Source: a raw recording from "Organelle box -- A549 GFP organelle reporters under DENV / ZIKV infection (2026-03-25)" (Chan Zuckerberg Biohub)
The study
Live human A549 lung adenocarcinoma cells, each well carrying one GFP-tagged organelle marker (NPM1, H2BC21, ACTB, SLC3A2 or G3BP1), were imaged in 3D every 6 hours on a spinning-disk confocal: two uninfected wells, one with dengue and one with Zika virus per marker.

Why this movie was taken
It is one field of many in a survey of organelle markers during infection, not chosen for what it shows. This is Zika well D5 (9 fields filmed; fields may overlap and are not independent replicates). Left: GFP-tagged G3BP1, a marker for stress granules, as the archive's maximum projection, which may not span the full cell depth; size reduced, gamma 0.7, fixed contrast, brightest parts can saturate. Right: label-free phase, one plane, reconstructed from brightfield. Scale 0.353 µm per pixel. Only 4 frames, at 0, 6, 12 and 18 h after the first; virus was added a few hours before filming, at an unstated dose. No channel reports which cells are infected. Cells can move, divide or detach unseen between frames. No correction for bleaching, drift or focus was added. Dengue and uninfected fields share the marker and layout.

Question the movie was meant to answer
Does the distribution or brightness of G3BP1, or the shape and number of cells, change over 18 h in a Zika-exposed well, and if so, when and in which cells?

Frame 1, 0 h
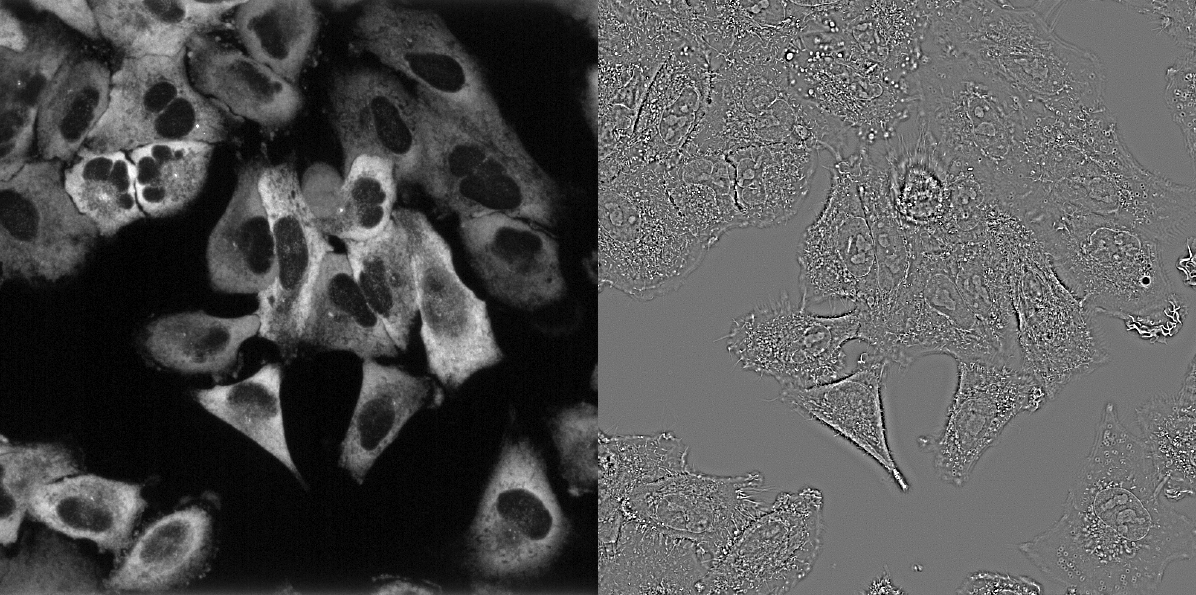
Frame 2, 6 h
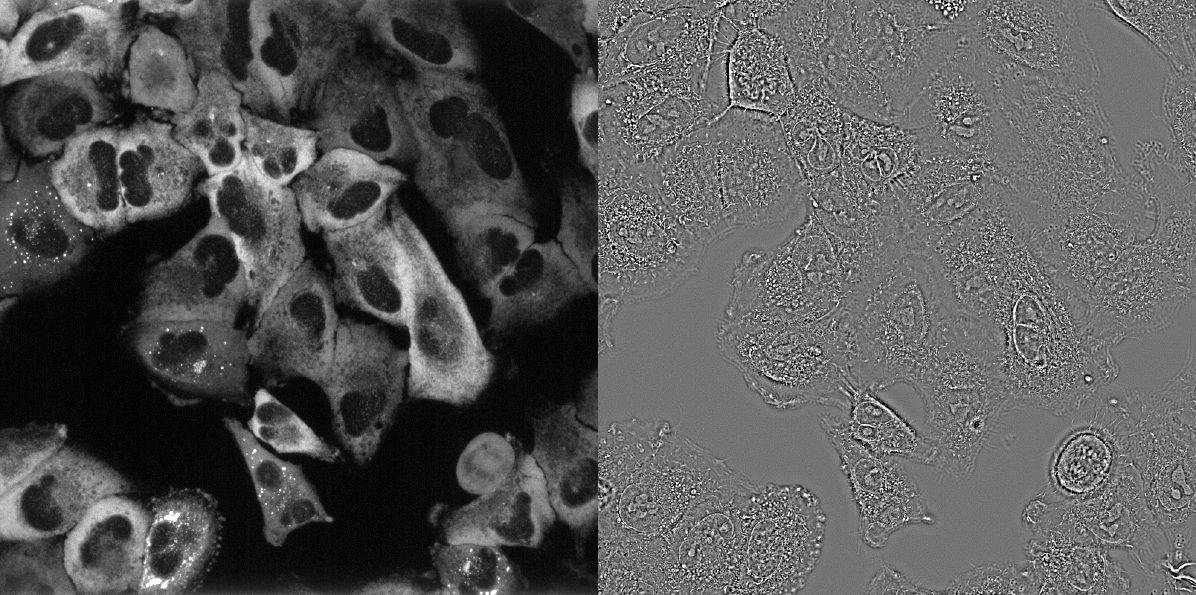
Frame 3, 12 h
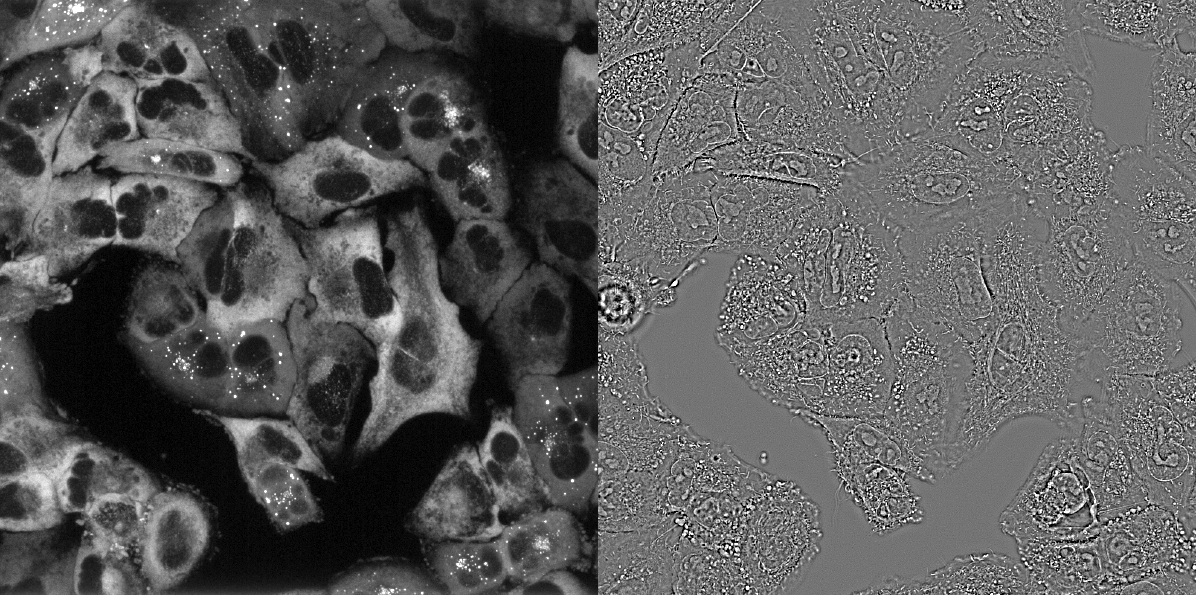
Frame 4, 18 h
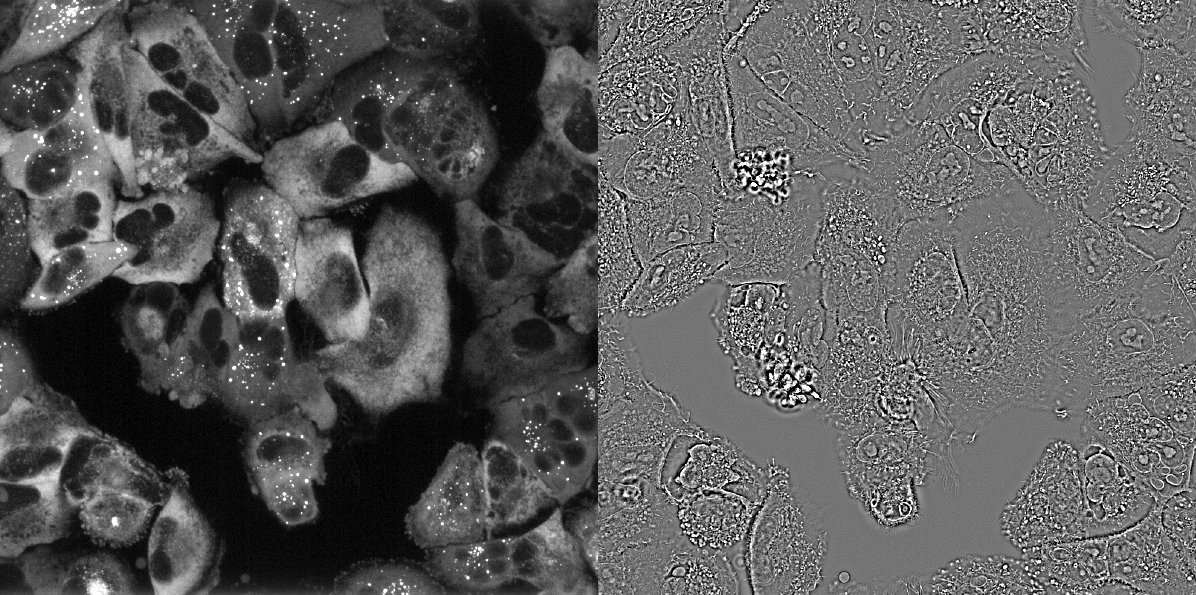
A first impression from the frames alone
Two kinds of G3BP1 assembly appear to coexist in one cell: discrete round puncta and a finely mottled juxtanuclear mass. Frames: several responding cells hold well-separated, bright, round puncta across the cytoplasm and also one compact patch of finer, dimmer, irregular grains beside the nucleus. The bright island cell at 18 h shows both. Knowledge: stress granules, RNase L-dependent bodies and flavivirus replication membranes can all be considered for G3BP1, and replication membranes are perinuclear. Inference: the patch may not be a pile of the same puncta. It may be G3BP1 on a perinuclear viral or ER compartment, while the round puncta are RNA-decay bodies or stress granules. That could partly reconcile conflicting reports on whether G3BP1 joins Zika replication sites.

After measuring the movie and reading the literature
Compact G3BP1 masses beside nuclei, besides dots
In one Zika-exposed well, the stress-granule protein G3BP1 forms round dots and also compact masses beside the nucleus; 8 of 8 unsaturated smooth masses picked by eye were too even to be piles of the dots measured, but 2 of 8 could be piles of dimmer, broader dots, and what the masses are was not tested.

What cannot be tested comes first: no viral, ER or centrosome marker and no z-stack was available, so the identity of the juxtanuclear mass is inference. Reduced, maximum-projected images could also make a heap of dim dots look like a separate body.

G3BP1 is normally spread through the cytoplasm and condenses into granules when translation stops or RNA is cleaved. The first reader proposed two assemblies in one cell: round dots and a finer, dimmer mass beside the nucleus.

The patches are there. In the named cells they are 1.6 to 3.3 times brighter than nearby cytoplasm, usually with dots in the same cell. Their grains are generally not dimmer than the dots, and grain size cannot be resolved. I simulated maximum-projected heaps of measured dots at matched brightness. Three of seven mottled or clustered patches overlap these heaps, one clearly; four are smoother than every run. But heaps of dimmer, broader dots fit all seven. The proposed distinction is therefore not established for the named cells.

A variant the reader did not list is stronger. The three Zika fields contain nearly smooth juxtanuclear masses. I chose nine by eye; one is saturated. All eight others are more even than any heap of measured dots, and six of eight more even than heaps of dim, broad dots. They are not reliably dot-free: only four had four or fewer detected dots nearby. An uninfected cell's ordinary bright cytoplasm passes the same texture test, so evenness argues against heaping, not for a special body. Compactness is the better contrast: detector hits outshining all their surroundings more than twofold numbered 27 in Zika frames at 6 to 18 h, three in dengue and none in eight uninfected frames, although hits include dot clusters and cell wedges. Bright dots rose about 13- to 30-fold in each Zika field and not in dengue or controls. All Zika fields come from one well.

The mass may be the viral ER compartment: Zika gathers ER beside the nucleus, and in fixed Huh7 cells G3BP1 overlaps dsRNA and co-fractionates with replication complexes (the nearest paper opened). Against it, G3BP1 was not enriched in replication organelles of A549 cells lacking RNase L. A centrosomal collection fits the position as well. The dots could be stress granules or RNase L bodies.

There is no source paper. What remains new is seeing compact masses and dots side by side in live A549 cells: a new case of a known kind. Z-stacks with dsRNA or NS3, ER and pericentrin markers, starting from the smooth masses, would decide it.

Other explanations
(a) Piled dots, blurred by maximum projection and size reduction: about 55% for the named mottled patches, about 20% for the smooth masses. For: dim broad piles fit 7 of 7 mottled or clustered main-movie patches and 2 of 8 smooth masses; measured dots fit 3 of 7. Against: measured-dot piles fit 0 of 8 smooth masses.
(b) Centrosomal/aggresome-like collection, about 25%. For: one juxtanuclear mass, nucleus indented round it, also in dengue. Against: nothing decisive; no pericentrin or vimentin.
(c) Locally crowded or thick cytoplasm without specific recruitment, about 20%. For: uninfected (115,210) has ratio 2.0 and passes the texture test. Against: it is a one-sided gradient; compact hits above 2.0 are absent from uninfected frames; a maximum projection does not sum thickness.
(d) Late degeneration in individual cells: one lobed cell is vacuolated as its patch fades by 18 h.
(e) Saturation erases texture in 1 of 9 smooth masses; not in the other 8.

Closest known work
Nearest: PMC6613768 (opened): ZIKV in fixed Huh7; strong G3BP1-dsRNA co-localisation, some with NS5, G3BP1 in replication-complex fractions. Same: G3BP1 leaves the diffuse state for virus-associated sites. Left as new: live A549 cells, with compact masses and dots side by side; the passages read do not compare two classes in one cell.
PMC10830107 (opened): A549 RNase L-KO, 24 h; SGs in 10% of ZIKV cells, viral RNA depleted from SGs, G3BP1 NOT enriched in replication organelles. Opposite, if the mass is the replication organelle; RNase L absent, fixed.
PMC5531678 (opened): TIAR, not G3BP1, concentrates in perinuclear foci with ZIKV RNA/NS1 in Vero; cites perinuclear sequestration of G3BP1 with JEV capsid.
PMC10754076 (opened): live imaging of perinuclear ER-based ZIKV replication compartments; no G3BP1 passage returned.
PMC7008361 (opened): G3BP1-positive small RNase L bodies, distinct from SGs.
PMC13336449 (opened): G3BP1 and flaviviral sfRNA condensates; its analysis masks the perinuclear replication organelle.
PMC12282152 (abstract only): an arterivirus recruits G3BP1 to replication sites without SGs.
Hou et al. 2017 (ZIKV, A549) was not found; known only through PMC6613768.

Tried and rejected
Automated patch finder: at its loose threshold it picks cell wedges and hits control cells (30 in 8 uninfected frames, none a compact mass by eye), so it is used only as a thresholded contrast. Classification was by unblinded eye and cells were not counted, so no prevalence is given. A check printed nothing and was repeated; a check's output was cut off and the full dot table is in a check. In-patch grain width failed. Phase SD inside versus outside did not separate patches reliably. A check's dot sample (1,658) includes noise and patch grains; checks used dots from five patch cells. Simulations assume Gaussian dots and a guessed axial spread, with 5 runs per density. Dengue: 2 of 3 masses were below all measured-dot piles but none excluded dim broad dots. The last uninfected comparison in a check was cut off by the output limit. Cell identity over 6 h, and whether a smooth mass becomes a dot cluster, could not be established.

